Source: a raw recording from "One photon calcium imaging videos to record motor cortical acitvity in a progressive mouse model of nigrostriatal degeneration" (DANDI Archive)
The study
MitoPark mice, which gradually lose nigrostriatal dopamine neurons, and control mice were imaged repeatedly at several ages during a reach-to-grasp task. The study asks how primary motor cortex (M1) activity and skilled movement relate to progressive dopamine loss.

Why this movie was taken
It is one of many sessions in that longitudinal collection, not picked for what it shows. It is a control (non-parkinsonian) mouse, ncb2065, at the 20-week age point, freely moving; no reach times are given. Cells are listed as layer 5 corticospinal neurons, expressing viral GCaMP6f (brighter when calcium rises as a neuron fires), seen from the side through a prism lens with a head-mounted one-photon microscope. Left: fluorescence with out-of-focus glow; any blood vessels look dark. Right: local change from baseline (dF/F minus its 25-pixel blur, which removes field-wide changes; black -0.3%, white +3.8%); active neurons appear as bright spots, but vessel edges can also show with motion or width changes. Recorded at 20 Hz, 7 frames averaged into each of 171 (about 0.35 s each), covering 0 to 59.45 s of a longer session. No motion or bleaching correction; scale not recorded; view may be rotated or mirrored.

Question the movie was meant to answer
Where and when are M1 neurons active in a control mouse during a reach-to-grasp session?

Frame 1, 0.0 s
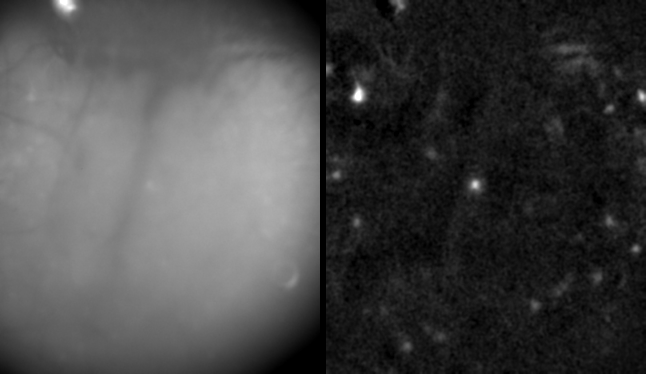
Corticospinal neurons in layer 5 of M1 are the cortex's direct line to the spinal cord. Each gathers input from other cortical areas and thalamus through its soma and a long apical dendrite, then sends spikes down its axon to spinal circuits, mostly interneurons, that help shape reaching and grasping. Dopamine tunes this output directly within M1 and indirectly through basal ganglia loops. This control mouse should have its dopamine neurons intact, so it shows the reference pattern against which progressive loss is judged. Spiking opens voltage-gated calcium channels, and GCaMP6f brightens within tens of milliseconds and fades over several hundred, so each averaged frame reports recent firing rather than single spikes.

At the start, activity is sparse. One neuron is strongly active, its teardrop soma tapering into what may be the base of an apical dendrite, and a second fires beside the broad vessel crossing the tissue. Perhaps a dozen scattered cells carry weaker calcium signals while most of the field stays near baseline, so these neurons are not firing as one block. The very bright body at the tissue edge shows paired dark and light flanks in dF/F, more likely slight brain motion than firing. Without reach times, none of this activity can yet be tied to movement.

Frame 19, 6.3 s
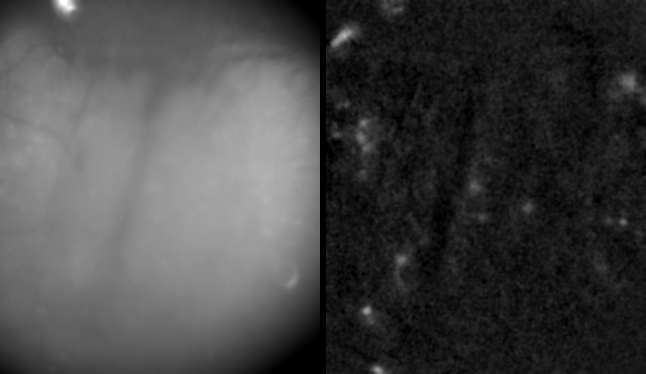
Firing passes from one small set of corticospinal neurons to another instead of rising across the population. The teardrop neuron and the one beside the broad vessel fade over about 2 to 3 s, longer than GCaMP6f usually takes to clear after a few spikes, so their firing probably tapered off or followed a strong burst. Other cells brighten in turn: several around 4 s, most of them brief, then a neuron in the lower part of the tissue by about 5 s, still active now. A loose cluster near the teardrop cell's position is also active now, perhaps neighbours sharing input. This turnover would let different cells contribute at different moments, though no behaviour is available to test that.

An elongated signal at the tissue margin grows over the last few seconds; it could be a soma with its dendrite or a shifting edge. The broad vessel, faintly bright at 3 s, is now dark along its length. Its outline has moved sideways with almost no change in width, so slight tissue displacement explains this, rather than neuronal silencing or vessel dilation.

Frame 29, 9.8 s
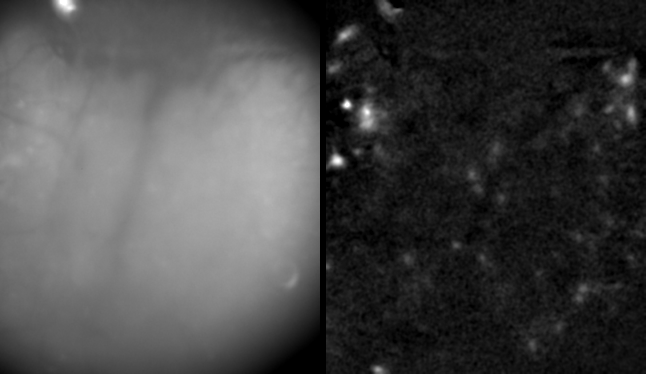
Several corticospinal neurons in and around the loose cluster near the teardrop cell's position fire strongly together by 9.8 s, while most of the population stays weakly active. The cluster had nearly gone quiet at 7.3 s, and single cells flickered on from 7.7 s. Between 9.1 and 9.8 s, at least three compact bodies rise sharply, the lowest one first, and they also brighten in the raw fluorescence, which favours firing over motion. Shared input could recruit neighbours this way, although out-of-focus light can make nearby cells look more synchronous.

Elsewhere the turnover continues. A neuron at the opposite margin is at its brightest from about 7.0 to 8.0 s and then declines so slowly that it is still clearly active at 9.8 s, as cells beside it light up; its spiking probably tapered rather than stopped. The lower neuron decays by 7.3 s, and the one beside the broad vessel by about 9 s.

The broad vessel and a thinner one turn bright along their length at 8.0 to 8.7 s, then fade. Both vessels shift sideways together at 8.0 s, which points to tissue movement.

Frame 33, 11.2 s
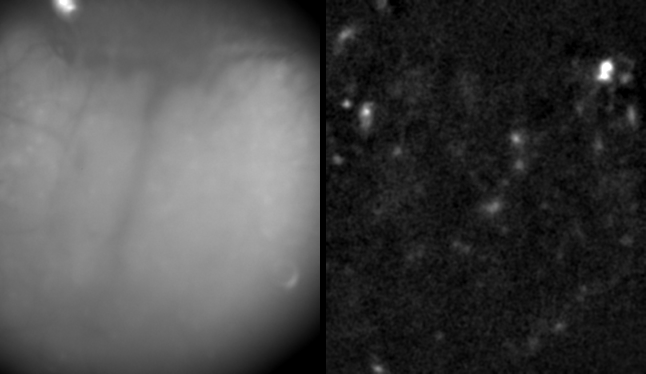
Corticospinal activity shifts from the cluster that fired together to neurons across the field. The cluster's three bright bodies dim at different rates: the lowest, which had peaked first at about 9.4 s, loses half its signal within about 1 s, while the largest stays bright until 10.8 s and is still clearly active now. Their staggered decline suggests that firing stopped at different times in each cell, or that burst sizes differed, so any shared input did not lock them together.

Near the opposite margin, a neuron climbs from 9.8 s to its brightest now, as its neighbour fades. A rise over about 1 s implies continued spiking rather than one brief burst. Its signal is now two-lobed, and the second lobe rises about half a second after the first, so two adjacent cells probably contribute. The thin line leaving the first brightens with its soma from 10.1 to 10.8 s, when the tissue is almost still, so a dendrite is more likely than a vessel edge.

In mid-field, weakly active cells go quiet by 10.5 s and others appear at 10.8 s. A faint streak beside the broad vessel hints at movement then, but several of these cells stay bright after it fades, favouring firing.

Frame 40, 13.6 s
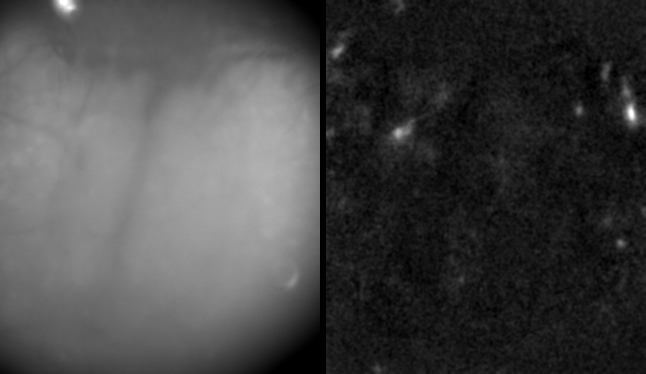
Corticospinal activity thins across mid-field and concentrates in a few neurons near one margin, until another cell fires near the earlier cluster. The three mid-field cells fade at different rates, with the last nearly gone by 12.9 s, and the two-lobed neuron declines over about 2 s. Meanwhile its elongated neighbour climbs to strong activity by 12.6 s and stays bright, which implies sustained spiking. Two other cells light up between 11.9 and 12.6 s, then dim, as expected after shorter bursts.

A soma beside the thin vessel leaves baseline at 13.3 s and is bright by 13.6 s, still rising, with a tapering process on one side. It lies several soma widths from the teardrop neuron, so it is a different cell. The elongated neuron also shows a thin extension. These could be apical dendrites, where back-propagating spikes or local dendritic spikes can admit calcium.

The broad vessel brightens at 11.9 to 12.6 s and darkens at 13.3 s as its outline moves one way and then the other, so this is tissue movement. The compact cells do not follow that reversal.

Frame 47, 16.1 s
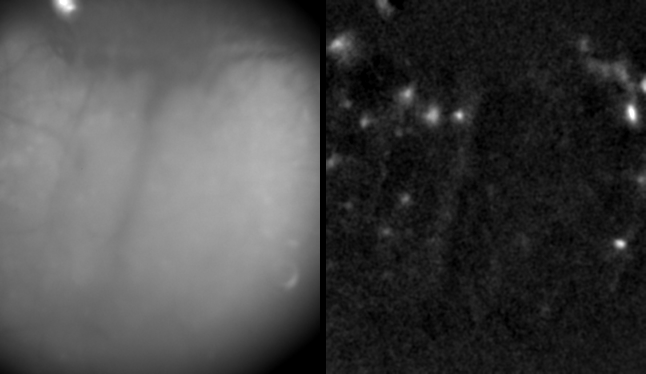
Corticospinal activity moves from one dominant neuron to a group of its neighbours, the broadest recruitment since the cluster fired at 9.8 s. The tapered soma peaks at 14.0 s, then fades over about 1.5 s, consistent with one burst followed by calcium clearance. After a lull at 14.7 s, several cells around it begin to brighten by 15.4 s. Two compact somata rise sharply by 15.7 s, a third joins at 16.1 s, and weaker cells appear deeper in the field. This staggered order suggests shared input reaching cells with different thresholds, rather than one synchronous volley.

At the opposite margin, the elongated neuron stays bright throughout, extending its sustained firing to at least 3.5 s. A lower neuron there, nearly quiet at 14.3 to 14.7 s, becomes strongly active again.

The broad vessel's paired light and dark edges, and a ragged band at the tissue margin, suggest movement during this recruitment. The compact somata keep brightening as the vessel streak weakens, favouring firing. The animal may have moved then, but nothing here identifies a reach.

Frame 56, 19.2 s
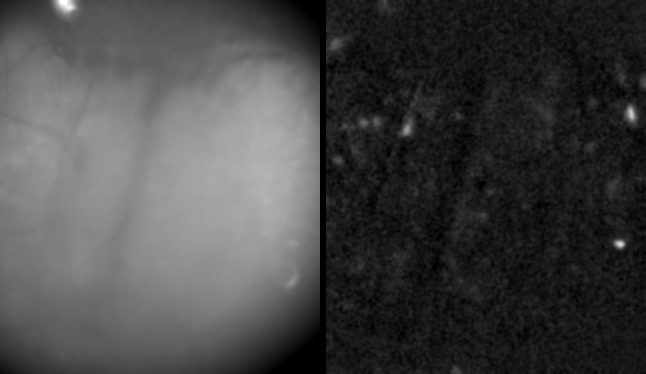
The broad recruitment collapses within about 2 s, and corticospinal activity returns to a sparse, rotating set of cells. Two of the three compact somata decay to a faint haze by 17.5 s, and the weak deeper cells go quiet by 17.1 s. The third dims at 16.8 s, brightens again at 17.1 to 17.5 s, then fades, so it probably fired a second burst independently of its neighbours.

Meanwhile a cell at the near margin jumps to the strongest signal in the group by 16.8 s and decays over about 2 s, as after one burst. From 18.2 s a tapered soma below the fading pair brightens, peaking near 18.9 s. The faint line leaving it at 19.2 s could be its apical dendrite.

At the opposite margin, the elongated neuron stays active for over 6 s, and the lower one peaks around 17 s before weakening. Their persistence through the collapse suggests a separate or longer-lasting drive. The ragged band has largely vanished, supporting movement as its cause.

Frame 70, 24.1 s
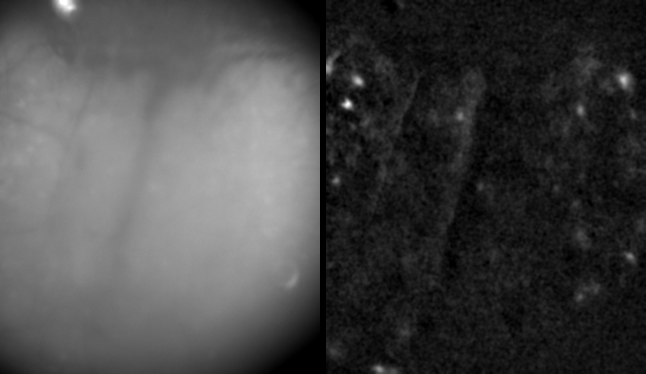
Sustained firing shifts between neighbouring corticospinal neurons at the opposite margin, while cells elsewhere fire in shorter turns. The elongated neuron, strongly active since about 12.6 s, declines steadily from about 18 s and is nearly quiet by 23.4 s. The cell just beyond it rises only from 19.9 s, dominates by 20.6 s and declines slowly, so it probably keeps spiking for several seconds. The first neuron had been fading for about 2 s before the second rose, so the second did not switch it off; separate inputs explain this better than a hand-off by mutual inhibition. The lower neuron fades to near baseline by 22.4 s, and by 23.4 s a cell close by is active.

Near the earlier cluster, the tapered soma has faded by 19.9 s, and a short row of cells lights up at 20.6 to 21.0 s, then blurs away. Its brightest member lies at the broad vessel, where the third compact soma fired twice at about 16 to 17.5 s, so the same neuron has probably fired again. Another soma rises at 22.4 s, peaks near 23 s and dims as a neighbour switches on at 24.1 s.

At 24.1 s both vessels gain bright edges, suggesting movement. Weak new spots then are therefore uncertain, whereas the bright neighbour, also visible in raw fluorescence, is probably firing.

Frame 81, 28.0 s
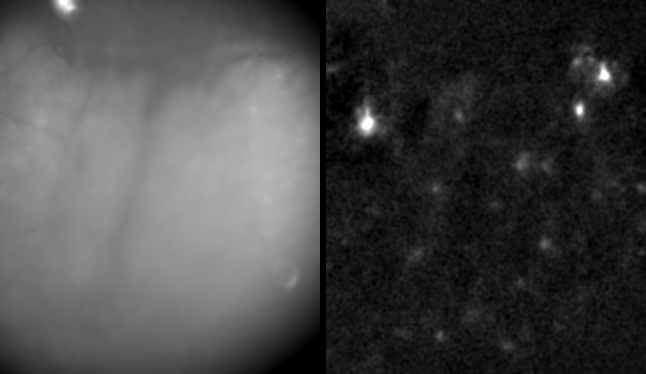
Corticospinal activity spreads briefly across mid-field, thins, then concentrates in strong bursts from three neurons. The two compact cells on the thin-vessel side fade over about 2 s, while the neuron at the broad vessel peaks near 24.5 s. It occupies the site that fired at about 16 and 20.6 s and glows again from 26.9 s, so this cell probably fires in repeated short bouts. By 25.5 s several scattered mid-field cells are active, but most weaken soon after. One rises further at 25.9 s and decays over about 2 s, consistent with a burst followed by calcium clearance.

At the position of the largest body in the 9.8 s cluster, an elongated, two-lobed signal stays moderate from 25.5 to 26.9 s, rises at 27.3 s, then becomes an intense soma with a tapering process by 28.0 s. Low-rate firing probably gave way to a burst, perhaps with calcium entering the proximal apical dendrite. At the opposite margin, one neuron brightens by 27.3 s and its neighbour intensifies by 28.0 s.

Both vessels show matching bright and dark flanks at 27.3 s, favouring tissue displacement. These flanks are largely gone by 28.0 s as the three somata peak, so firing explains them better. The bursts could accompany a movement, but no reach can be identified.

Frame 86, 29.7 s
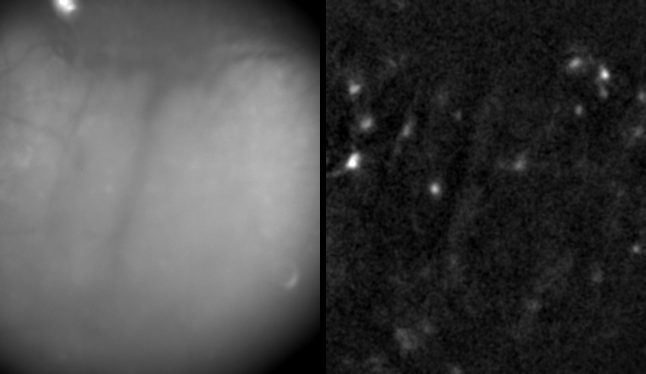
The three-neuron burst subsides, and firing passes to a mid-field corticospinal neuron and then to cells flanking the tapered soma. That soma stays intense until about 28.7 s, then loses half its signal over the next second, consistent with its burst ending and calcium clearing. Its process fades from view before the soma does. Thin dendrites generally clear calcium faster, but the process may simply have dropped below detection.

The compact mid-field neuron, which had already burst at 25.9 s and stayed weakly active, climbs to a second and brighter peak at 28.7 s, then decays gradually, as after a short burst. At the opposite margin, activity spreads to adjacent bodies by 28.3 to 28.7 s, so neighbours joined the first neuron before all weakened.

By 29.4 s two somata beside the fading tapered cell switch on, and the lower one strengthens by 29.7 s. It is also visible in raw fluorescence, which favours firing; the thin line leaving it could be a dendrite. The elongated streak along the thin vessel at 29.7 s coincides with a slight tissue shift, but it lies exactly where another tapered soma fired near 18.5 s, so weak firing of that neuron probably contributes.

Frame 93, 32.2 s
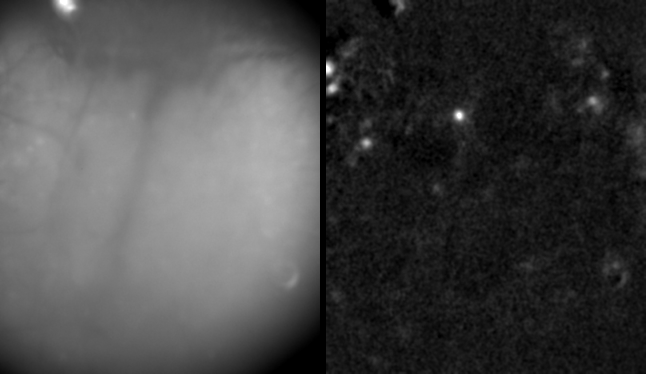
Corticospinal activity drains from most of the field over about 2 s, then one neuron between the two vessels fires strongly. It is faint until 30.8 s, stronger by 31.5 s and intense at 31.8 to 32.2 s, when it also stands out in raw fluorescence. Weak firing probably escalated into a burst while its neighbours quieted, so its drive seems separate from theirs. The site is the one at the broad vessel that brightened near 16, 20.6, 24.5 and 26.9 s, so one neuron probably returns every few seconds.

The cells flanking the former tapered soma fade together, and scattered deeper cells go quiet by 31.5 s. The opposite-margin group stays active to 30.4 s before dimming; a cell just below it takes over by 32.2 s, as another soma brightens near the earlier cluster. The mid-field neuron remains faintly visible 3.5 s after its peak, suggesting some continued firing rather than the single short burst I proposed.

The elongated signal by the thin vessel keeps a compact core after the broad-vessel streak fades, so it includes the soma already seen there. Bright spots at the near margin at 32.2 s coincide with displaced edges and remain uncertain.

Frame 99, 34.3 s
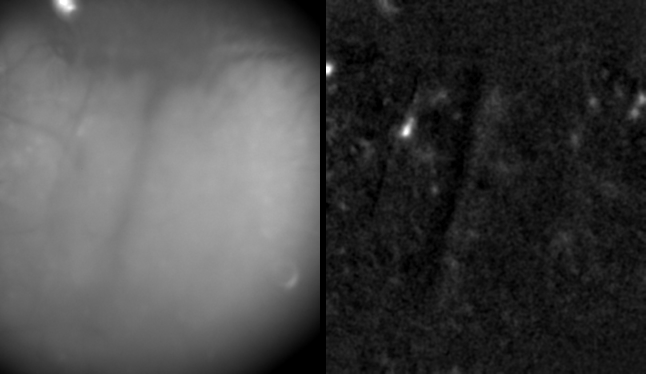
Corticospinal activity briefly spreads to scattered deeper cells, then contracts until a tapered neuron beside the thin vessel fires strongly. The intense neuron between the vessels decays over about 1.5 s, as expected when a burst ends and calcium clears. The somata near the earlier cluster and at the opposite margin peak around 32.5 to 32.9 s and then fade at a similar rate, so these cells overlap in time but start and end up to a second apart. The lingering mid-field neuron brightens again at 32.9 to 33.2 s, supporting renewed spiking rather than slow clearance alone.

By 33.9 s the tapered soma is rising. At 34.3 s it is brightest and visible in raw fluorescence, with a process that could be its apical dendrite. It lies where the tapered soma fired near 18.5 s, and not where the cluster cell burst at 28.0 s, so it is probably the former firing again. Both vessels darken as it brightens because the tissue shifts sideways, which could exaggerate the process, but the compact soma favours firing. One near-margin spot outlasts the ragged edges there, making a neuron more plausible, though not certain.

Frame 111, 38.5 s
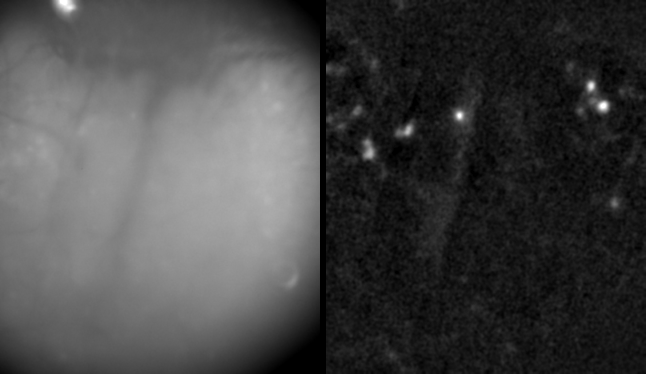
Two separated corticospinal neurons brighten together twice, about 3 s apart, each time with a different cell near the earlier cluster, while a pair beside the thin vessel peaks between those episodes. At 35.7 s the neuron between the vessels, one near the earlier cluster and one at the opposite margin are bright as the tapered neuron fades. All three weaken by 36.4 s. By 38.5 s the first and last are strong again, but near the cluster an adjacent soma now outshines the one active before. Shared input could recruit overlapping sets repeatedly, although two coincidences among so many active cells could be chance.

The tapered neuron's signal regrows by 37.1 s with a lobe on a different side from its earlier process, matching the soma that fired at 14.0 s, so that neighbour has probably joined it. The lobe peaks near 37.4 s and the tapered cell near 37.8 s; both are dimming by 38.5 s. At the opposite margin, a second neuron rises by 37.1 s and remains strong when the first returns, while a lower cell peaks more briefly.

The broad vessel brightens at 38.5 s as its outline shifts slightly, suggesting local movement, but the compact soma there also stands out in raw fluorescence, favouring firing.

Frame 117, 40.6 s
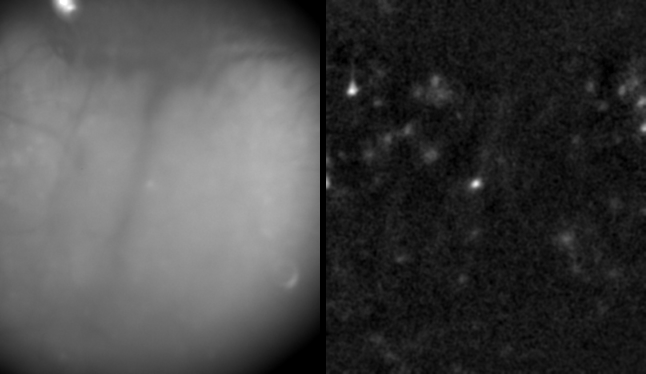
The neurons that had brightened together stop contributing at different rates, and corticospinal activity moves to a neuron flanking the broad vessel and then to new cells at both margins. The soma between the vessels loses half its signal by 39.2 s, whereas the opposite-margin pair fades over about 2 s, with one cell briefly rallying at 39.2 s. Any shared input therefore did not set a common end to their firing.

The neuron flanking the broad vessel sits where a cell was active at the start of the movie, so it is probably the same one returning. It is faint at 38.8 s and climbs steadily to 40.6 s, when it also stands out in raw fluorescence. A rise over almost 2 s implies continued or accelerating spiking rather than one brief burst. It strengthens after the broad-vessel streak has mostly faded, which favours firing over movement.

At 40.6 s a tapered soma near one margin, weakly active for about a second, brightens within one frame, with a thin straight process that is probably its apical dendrite. A hazy group between it and the broad vessel and cells at the opposite edge also brighten, perhaps beginning a wider recruitment. The haziness suggests somata out of focus.

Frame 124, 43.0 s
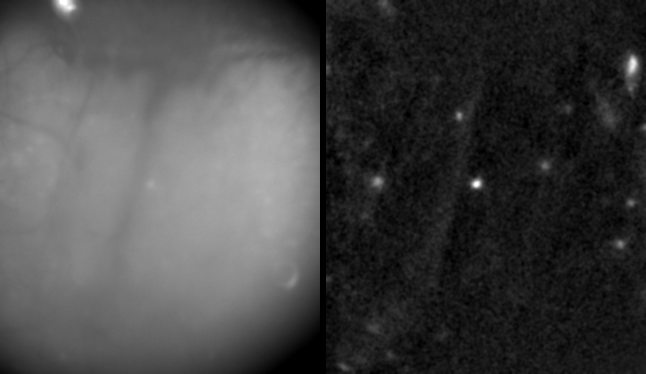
The wider recruitment hinted at 40.6 s does not develop; one corticospinal neuron beside the broad vessel keeps firing while others take short turns around it. That neuron strengthens to about 42.0 s and by 43.0 s has lost roughly a quarter of its raw signal. It has now been bright for nearly 4 s, which implies continued spiking rather than slow clearance of one burst. The tapered soma fades within about 1 s and is gone by 42.0 s, as after a brief burst. The hazy group narrows to one compact cell at 40.9 to 41.3 s before fading, so at least one of its members outlasted the others.

A cell toward the opposite margin peaks at 42.0 s, then the recurrent neuron between the two vessels jumps up at 42.3 s; both lose most of their signal within about 1 s. By 43.0 s cells near the thin vessel, in mid-field and at the opposite margin are active. An elongated body at that margin brightens steadily from 42.3 s, perhaps a soma with its dendrite. Vessel streaks at 42.3 to 43.0 s suggest movement, so that elongated signal and the hazy patch beside it remain uncertain.

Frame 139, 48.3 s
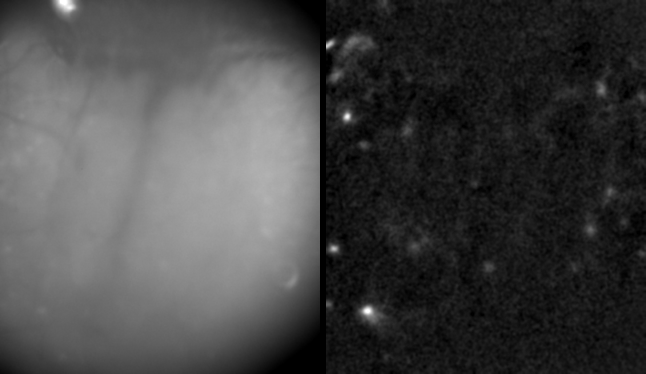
Corticospinal activity peaks briefly in several scattered neurons, thins to one of its lowest levels so far near 46.9 s, then shifts to cells along the margin on the thin-vessel side. Four somata, near the thin vessel, between the vessels, in mid-field and at the opposite margin, peak in turn between 43.4 and 44.1 s, and all dim by 44.8 s. A vessel streak is present as they rise but has gone by 44.1 s while they stay bright, which favours firing. Shared input could explain the overlap. The broad-vessel neuron fades gradually and remains detectable at 47.6 s, so its firing probably tapered off over several seconds rather than stopping abruptly. The elongated opposite-margin body outlasts the vessel streaks, making a neuron more plausible, and fades before a neighbour fires at 45.5 s.

On the thin-vessel side, the lower soma that fired near 5 s is active again at 46.5 s, a hazier signal overlaps it at 47.6 s, and the soma fires strongly at 48.3 s, visible in raw fluorescence. Two overlapping cells probably alternate there. The straight opposite-margin streak ending near a soma at 47.6 s could be a dendrite or vessel edge. The arc at the tissue edge at 48.3 s more likely reflects movement.

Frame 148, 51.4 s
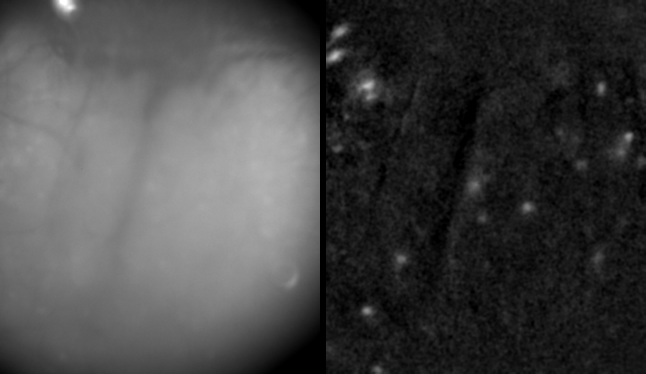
Corticospinal firing peaks in one neuron at the opposite margin, then passes to cells near the thin vessel and beside the broad one. The margin neuron starts to brighten at 49.0 s and is intense by 49.3 s, visible in raw fluorescence, then fades over about 2 s, as after a strong burst. A thin process brightens with its soma, runs away from the tissue edge, then bends and appears to fork or cross another fibre; it dims within about 1 s. No vessel streak accompanies it, so a neurite of this cell is likely, though its direction does not show whether it is an apical or basal dendrite. The streak at 47.6 s followed a different course and is not explained by it. A neighbour above peaks at 49.7 to 50.4 s.

On the thin-vessel side, the upper soma fades from 49.0 s as cells below it take short turns. Above them, a hazy, lobed group builds from 49.7 to 51.4 s, probably overlapping neurons.

The broad vessel darkens from 50.4 s, with one bright flank, because it shifts sideways with little change in width. One cell beside it fades as that flank strengthens, favouring firing; its neighbour, lying on the flank, is less certain.

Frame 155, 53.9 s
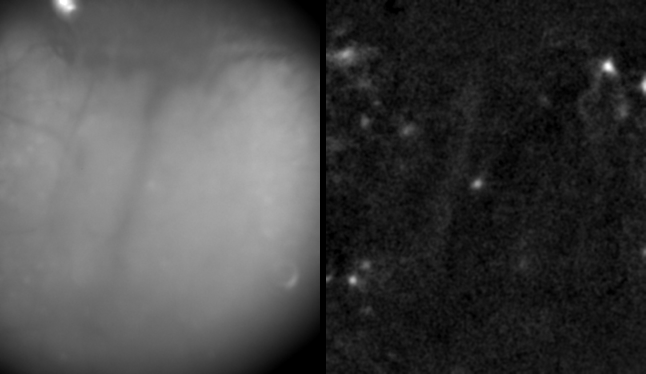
Corticospinal activity drains to one of its quietest points by 53.2 s, then restarts in a few separated neurons. The mid-field and opposite-margin cells fade over about 1 to 1.5 s after 51.8 s, roughly as calcium would clear if their spiking stopped within a short period. A shared drop in excitatory drive or a rise in local inhibition could produce such a lull. The lower soma on the thin-vessel side peaks later, near 52.1 s, and outlasts most of them. The hazy, lobed group there breaks up by 52.5 s.

The signal on the broad vessel's flank, which I called uncertain, persists after the flank vanishes, so it probably includes a neuron. It weakens by 53.2 s without quite vanishing, then grows into a compact soma by 53.9 s, also visible in raw fluorescence, at the site that fired for several seconds around 42 s. An opposite-margin soma climbs from near baseline to intense between 53.2 and 53.9 s, implying a strong burst. It lies where the two-lobed signal fired near 11 s, and the faint line leaving it follows much the same course as the one seen then. Reappearing with a second burst from the same soma makes that line a neuronal process rather than a displaced edge.

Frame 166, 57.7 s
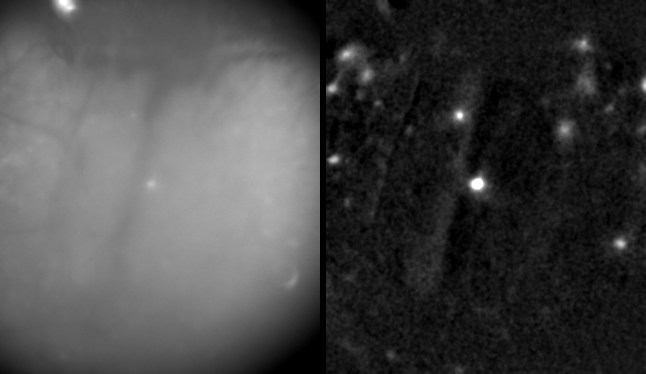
One corticospinal neuron beside the broad vessel escalates into the strongest firing seen so far, while others take shorter turns around it. Its compact soma brightens from 53.9 s to 57.7 s, saturating the dF/F display and exceeding its own 42 s peak in raw fluorescence by more than half. A climb over about 4 s needs continued spiking, with calcium entering faster than it clears. No strong vessel streak accompanies most of the rise, so the uncertain flank signal now looks securely neuronal.

On the thin-vessel side, a soma fires by 55.3 s with a thin, straight process, probably its dendrite. It sits where the teardrop neuron was active at the start, so that cell has probably fired again after a long silence. The process is gone by 56.0 s while the soma remains active, as after a brief burst. An elongated cell nearby, at the site of the tapered soma that fired at 34.3 s, peaks around 55.6 to 56.3 s and is nearly silent by 57.7 s. The opposite-margin soma fades by 55.3 s, and different cells there become active from 56.0 s.

The recurrent neuron between the vessels starts at 57.0 s and strengthens by 57.7 s. Streaks along both vessels then suggest movement, but its earlier onset favours firing.

